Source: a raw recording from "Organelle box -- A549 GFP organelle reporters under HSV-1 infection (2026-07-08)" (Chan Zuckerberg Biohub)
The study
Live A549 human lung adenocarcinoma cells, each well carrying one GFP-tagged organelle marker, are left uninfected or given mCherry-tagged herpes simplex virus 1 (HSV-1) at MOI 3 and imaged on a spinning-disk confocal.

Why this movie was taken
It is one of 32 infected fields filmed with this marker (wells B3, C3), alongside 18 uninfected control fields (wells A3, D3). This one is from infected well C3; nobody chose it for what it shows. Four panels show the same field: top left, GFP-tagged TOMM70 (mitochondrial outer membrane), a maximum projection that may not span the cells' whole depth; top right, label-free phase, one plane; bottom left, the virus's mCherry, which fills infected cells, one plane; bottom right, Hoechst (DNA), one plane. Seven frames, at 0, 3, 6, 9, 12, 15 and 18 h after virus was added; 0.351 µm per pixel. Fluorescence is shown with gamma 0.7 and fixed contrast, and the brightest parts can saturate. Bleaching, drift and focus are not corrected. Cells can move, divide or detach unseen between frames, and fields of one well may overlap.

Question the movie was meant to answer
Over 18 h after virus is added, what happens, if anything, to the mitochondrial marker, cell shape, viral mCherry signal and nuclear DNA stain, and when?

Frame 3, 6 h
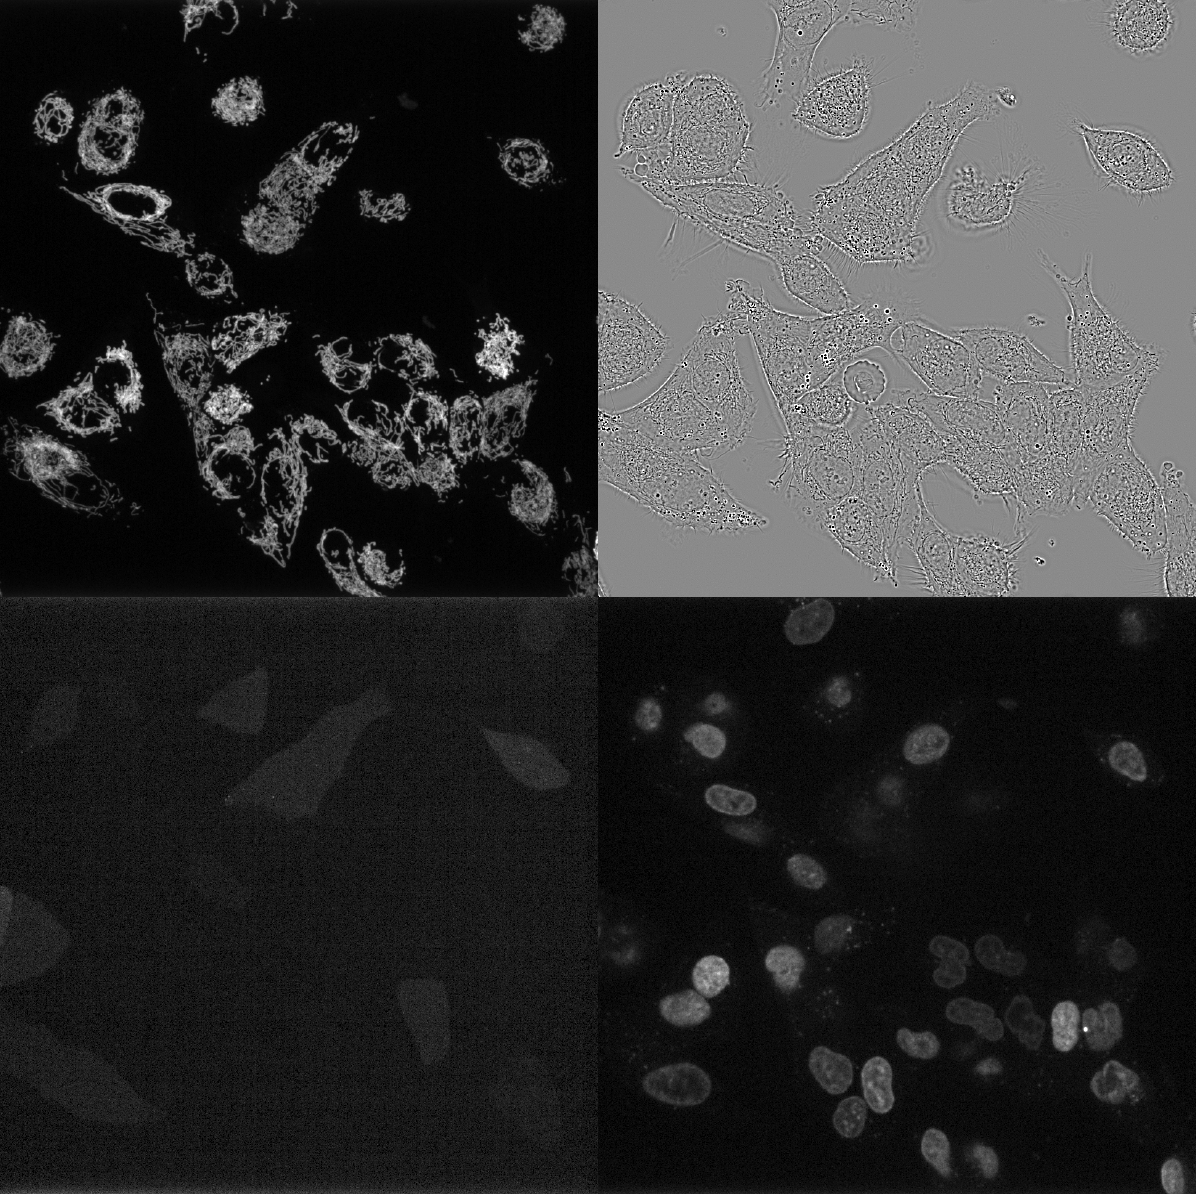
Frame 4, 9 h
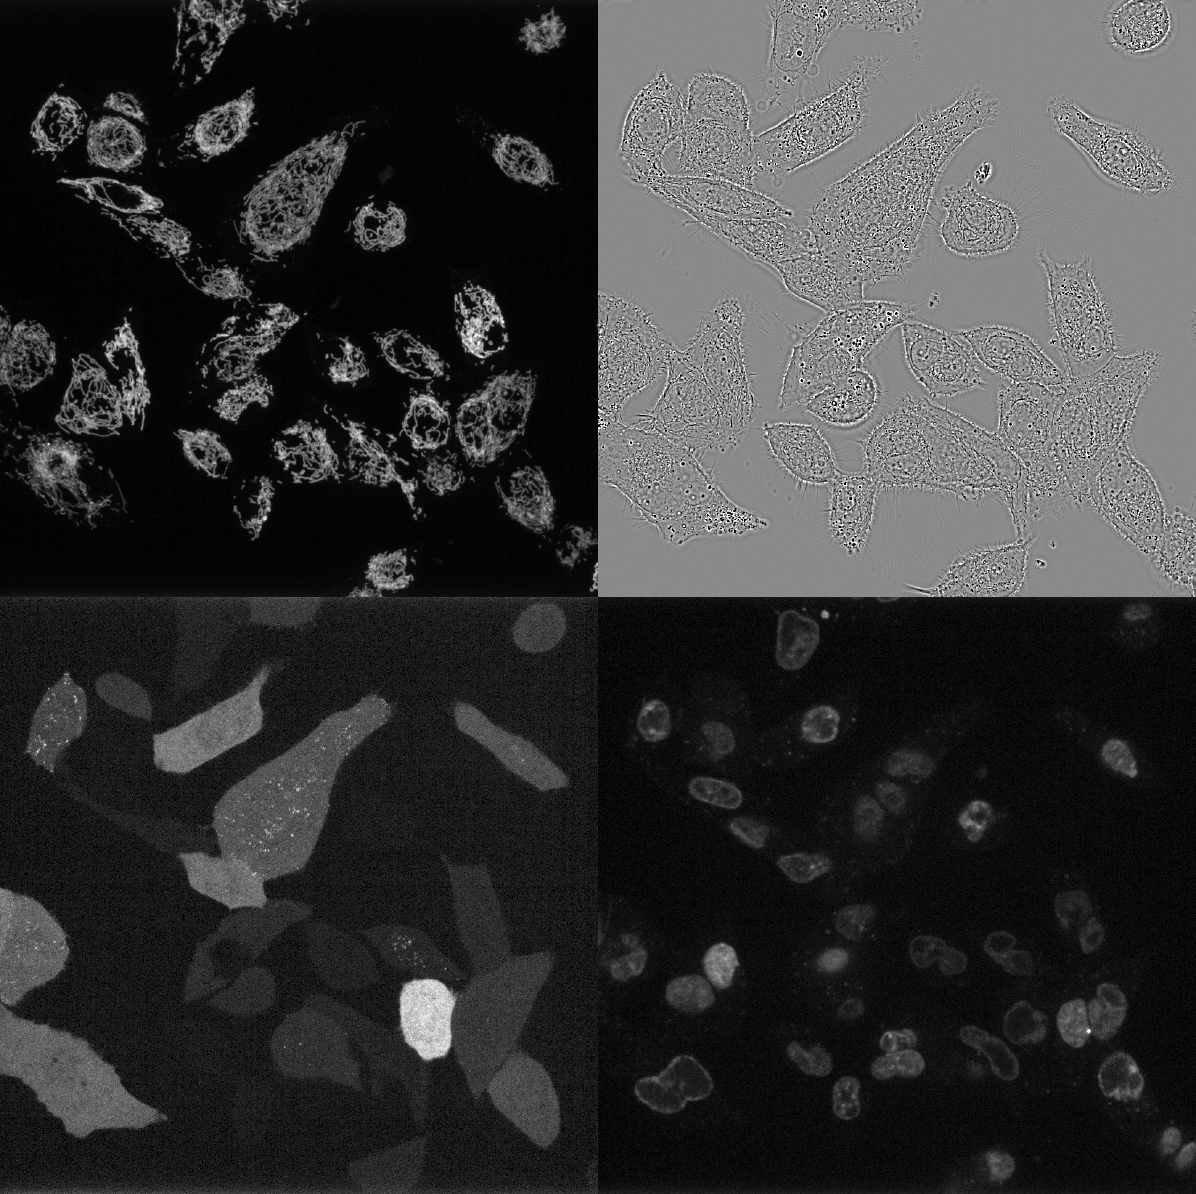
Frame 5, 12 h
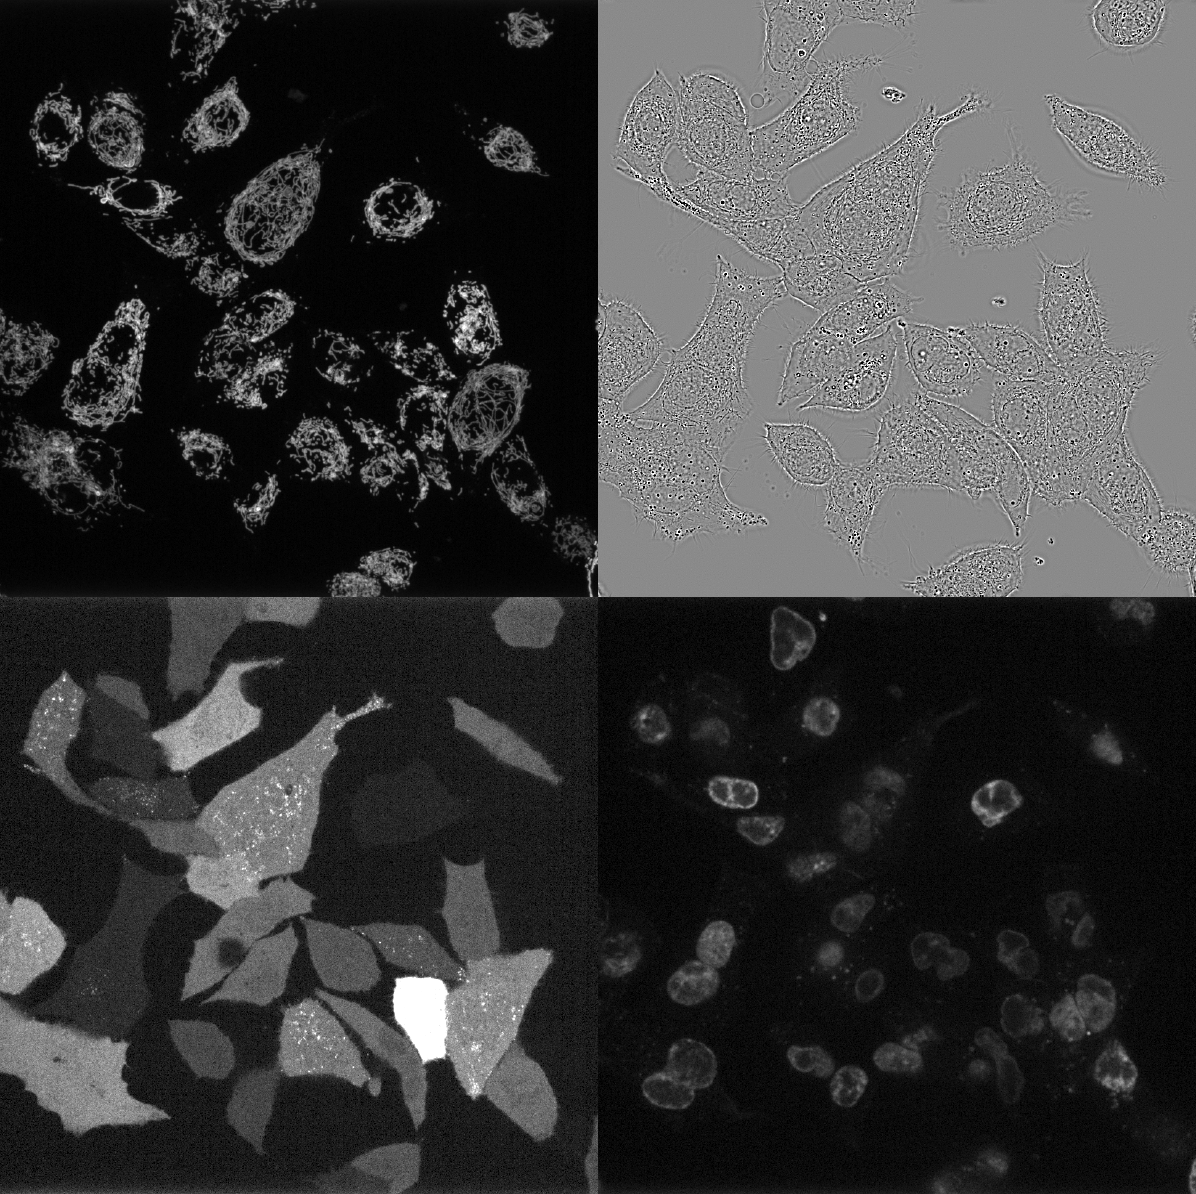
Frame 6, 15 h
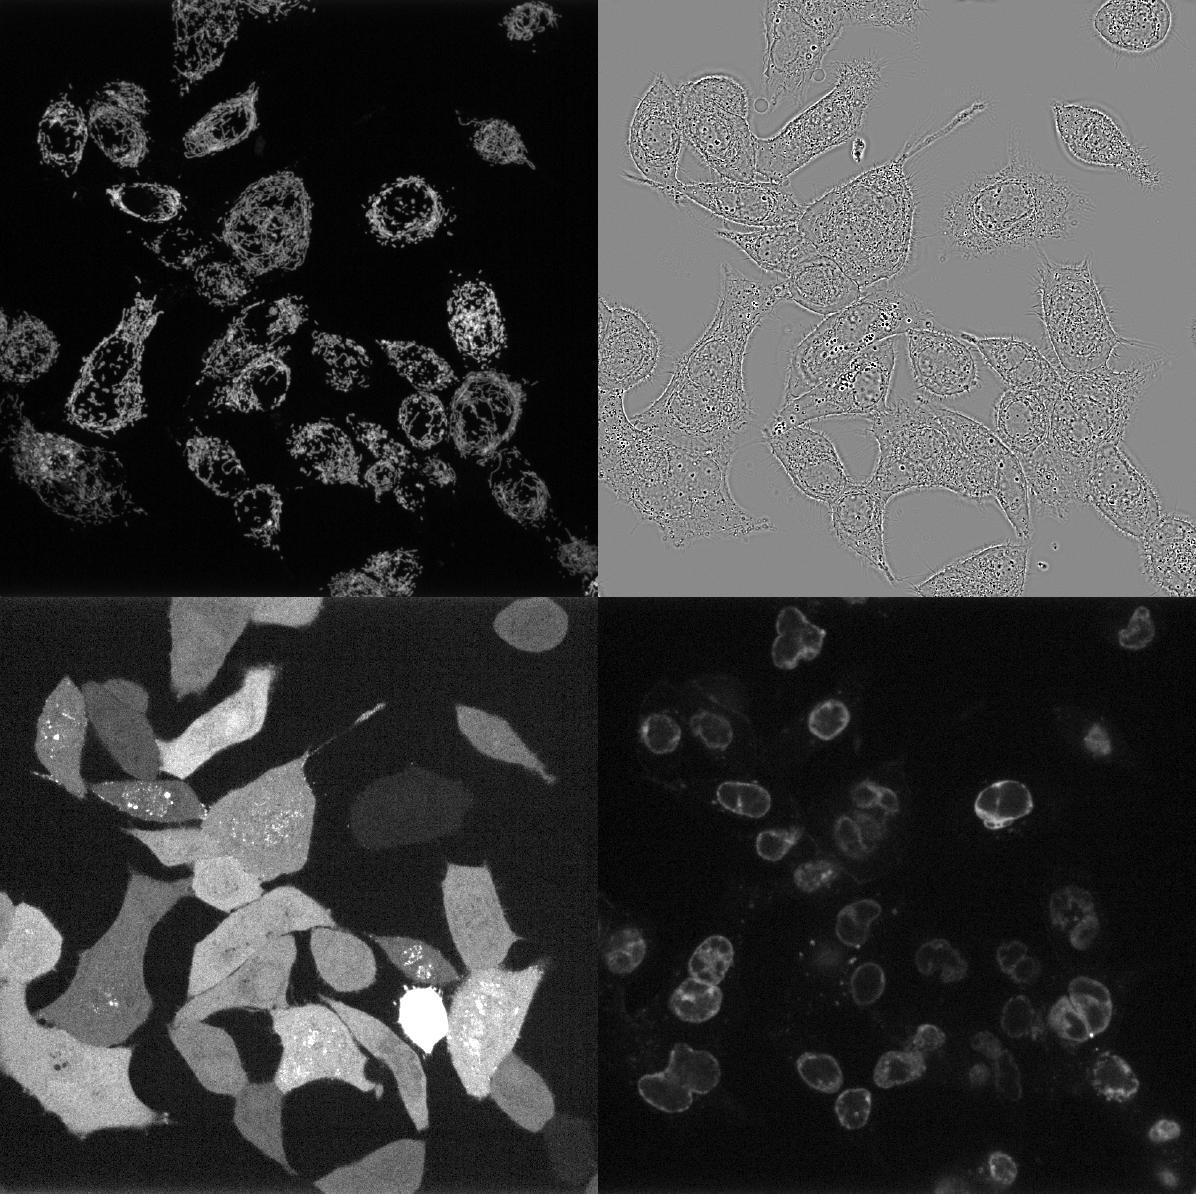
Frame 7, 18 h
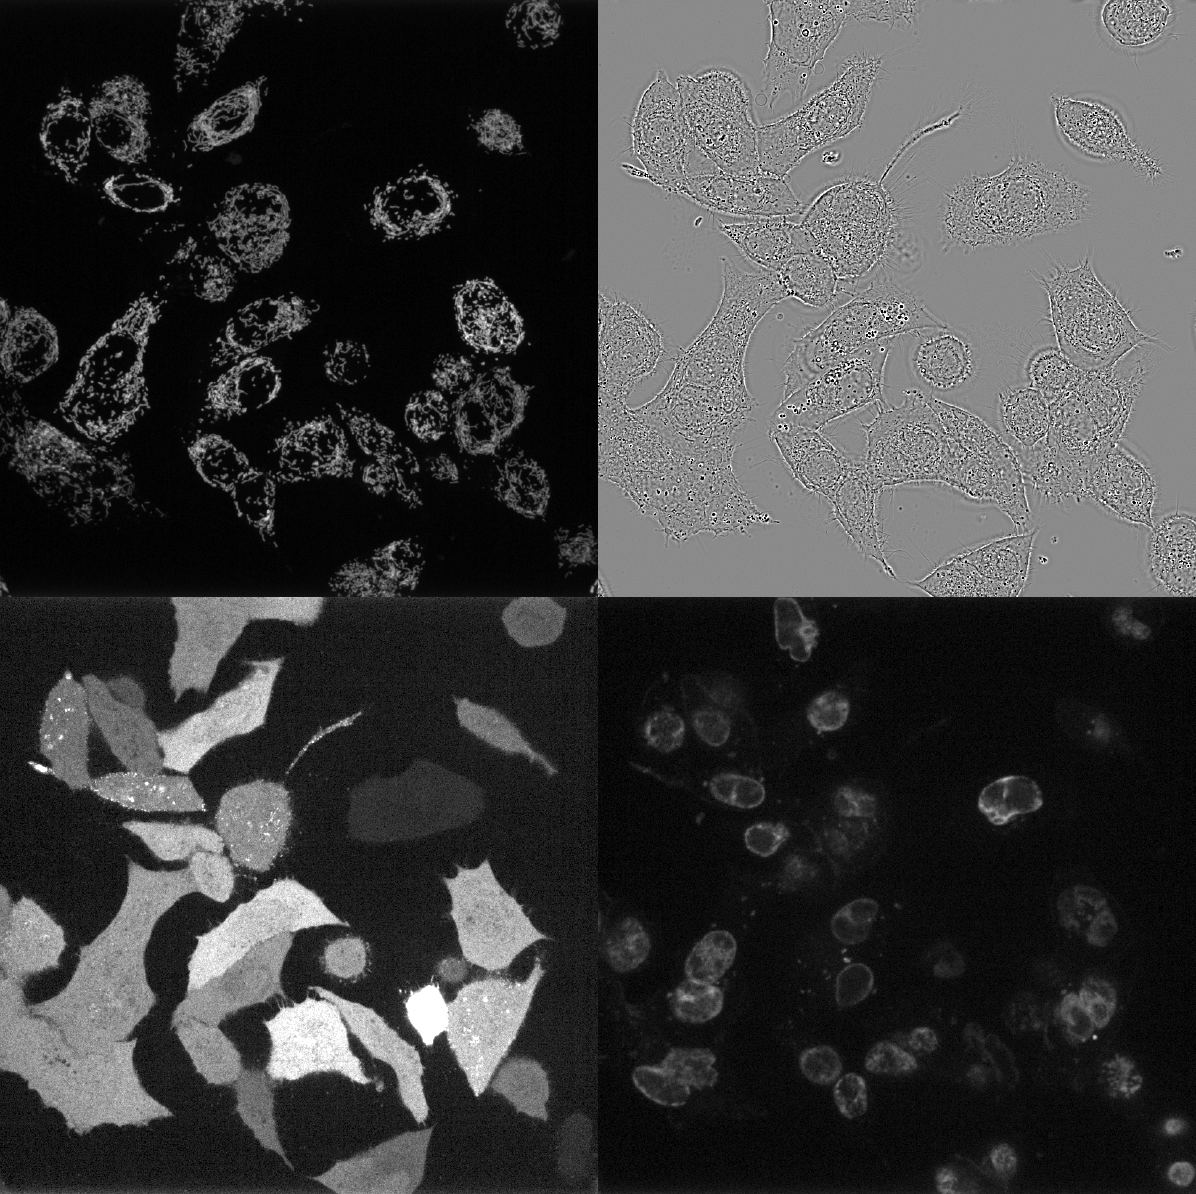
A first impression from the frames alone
Advanced chromatin displacement and nuclear enlargement in a cell with almost no viral reporter. Hoechst clumps at 9 h while mCherry is not clear, resolves into a strong rim and strands by 12 h, and the nucleus measures about 240 then 320 µm² at 12 and 15 h, while mCherry stays the dimmest of the in-focus spread cells to 18 h. Marginated chromatin is established for HSV-1 replication compartments, so DNA replication probably proceeds here with poor reporter output. Possible causes are a virus that lost or silenced mCherry, host shutoff or a block in late expression. Thin spreading lowers single-plane mCherry but is unlikely to explain the whole gap, because other flat cells are far brighter.

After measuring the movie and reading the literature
Advanced nuclear infection signs with weak viral reporter
One infected lung cell shows the strongest virus-type rearrangement of its DNA in the field while its red viral reporter levels off about seven times below the typical cell; such cells are few (4 of 47 rearranged nuclei at 15 h in four infected fields), and the cause was not tested.

HSV-1 replicates in nuclear compartments that push host chromatin to the nuclear edge, and the nucleus then enlarges (established; PMC6832731). Did one cell reach that state with almost no viral reporter? The cause cannot be tested here: there is no ICP8, viral DNA, genome count or mCherry stack.

What is seen: after rounding at 6 h the cell respreads; its Hoechst is clumped at 9 h and becomes a bright rim with a dividing strand by 12 h. Its rim ratio rises from 1.1 at 0 h to 2.6 at 12 h and 3.95 at 15 h, higher than every other segmented nucleus in the field at those times (0 of 28, 0 of 29), but 8 of 31 were ahead of it at 9 h. Nuclear mCherry is not separable from uninfected variation at 9 h, then low but real: 7.7, 13.2 and 14.2 against field medians of 45, 90 and 110. The size claim needs trimming: about 217 um2 at 0-3 h, 208 at 12 h, 270-300 at 15-18 h.

Could the imaging make it? mCherry and Hoechst are single planes, so thinness can exaggerate the gap, and gamma was inverted first. The in-focus nucleus is itself dim, and signal summed over the footprint stays three to four times low (approximate). Three-hour frames hide onset times.

Counts are small. Across four infected fields 4 of 47 rimmed nuclei at 15 h had m below 20, one per field; in two controls no real nucleus among 408 objects was rimmed. The B_3_4 case was brightening at 18 h, so it is late rather than persistently low. Of 18 tracked nuclei equally dim at 12 h, the three rimmed ones, from one well, finished at 14-26 and the 15 unrimmed at 27-173. This test was post hoc, includes the prompting cell, and weakens with a looser rim cut, where two of six reached 68 and 87. Flat late curves are common (38 of 87). In general, rim and mCherry rise together, weakly.

Low reporter is a known, fairly stable property of single infected cells, moderately correlated with replicating genome number (PMC5161387); low late-protein fractions can contain replicated viral DNA, though the lowest hold far less (PMC12153267). Ordinary heterogeneity is the best reading; reporter loss, silencing or an expression block remain open. No paper read pairs live margination with reporter amplitude per cell, which is all that is left as new. The practical point is a caution: an mCherry threshold would score this cell as barely infected although its nucleus looks advanced.

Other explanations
1. Reporter lost, mutated or silenced in most of the infecting virus, about 15%. Needs plaque or sequence tests; not testable here. Low but non-zero signal would need mixed infection or partial silencing.
2. Late-gene or translation block / host shutoff, about 10%. Needs viral protein staining; not testable. The 15-18 h plateau is general (median fold 1.13). Ordinary TOMM70-GFP is weak evidence because stable protein was already present.
3. Thin cell or single-plane sampling: under 5% as the whole cause, likely contributes. Nucleus in focus reads m 13 and cytoplasm 9.8 at 15 h; footprint-integrated signal is still 3-4x low. The decisive test, a mCherry stack, does not exist.
4. Late infection: under 5% for the target, since chromatin is clumped at 9 h and most rimmed in the field at 12 h; but 8 of 31 nuclei had more rim at 9 h, so it is not unusually early. It does fit the B_3_4 case.
5. Non-viral chromatin change (stress, dying): about 3%. The cell respreads and persists to 18 h; none in controls.
6. Bleed-through or neighbour glare: excluded for 12-18 h by the cell-shaped footprint and no nuclear mCherry in controls.

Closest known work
Nearest: PMC5161387 (opened, passages), Cohen & Kobiler 2016. CMV-mCherry HSV-1 in single cells; brightness correlates with viral gene expression, a UL25-mVenus late reporter and number of replicating genomes (r 0.50-0.57), and relative brightness mostly persists. Same: stable low-reporter infected cells. Differs: Vero/HFF/HeLa, no chromatin readout in the passages read. Left as new: only the per-cell pairing of live chromatin margination with low reporter, in a handful of A549 cells.
PMC12153267 (opened): Venus-Us11 sorted HeLa fractions; viral DNA rises 57.8-fold f1-f3 and 5.2-fold f3-f6, no difference f3 vs f4; fractions below the threshold contain replicated DNA and B capsids. Differs: fractions, late fusion protein, no live nuclei. It also cuts against decoupling: the lowest fraction has far less viral DNA.
PMC6832731 (opened, passages): live Hoechst margination with EYFP-ICP4 compartments; nuclear volume 690 to ~1000 um3 at 12-16 h. Not compared by reporter level; SXT cells sorted EYFP-positive.
PMC10901367 (opened, passages): early YFP onset poorly predicts late RFP onset (R2 0.23, neurons). No chromatin.
PMC7948757 (opened, passages): staged reporter virus, strong heterogeneity at MOI 3; cites chromatin displacement and nuclear growth as known.
PMC10374626 (opened, passages): infected cells classed by ICP4/ICP27 and by replication compartments.
PMC5378911, PMC5138200: abstracts only.

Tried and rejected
First nuclear segmentation broke rimmed nuclei into fragments and was replaced. A link between total Hoechst and dim mCherry among rimmed nuclei was not found (Spearman -0.23, -0.11, -0.02, -0.15 at 9, 12, 15, 18 h). Two bright-rimmed C_3_15 nuclei (near 414,163 and 460,205) reach m 87 and 42 by 18 h, so they are late or overlapped, not persistently dim. A scaled-down curve shape as a distinguishing mark: dropped, since 36-38 of 87 tracks are as flat. "Ahead of most brighter cells at 9 h": narrowed, 8 of 31 nuclei had more rim. Two B_3_4 hits at 6 h (m 1.0) not used: atypical objects of 85 and 663 um2, one at the field edge. The control hit is debris. Area at higher thresholds fails for rimmed nuclei. More controls: refused.

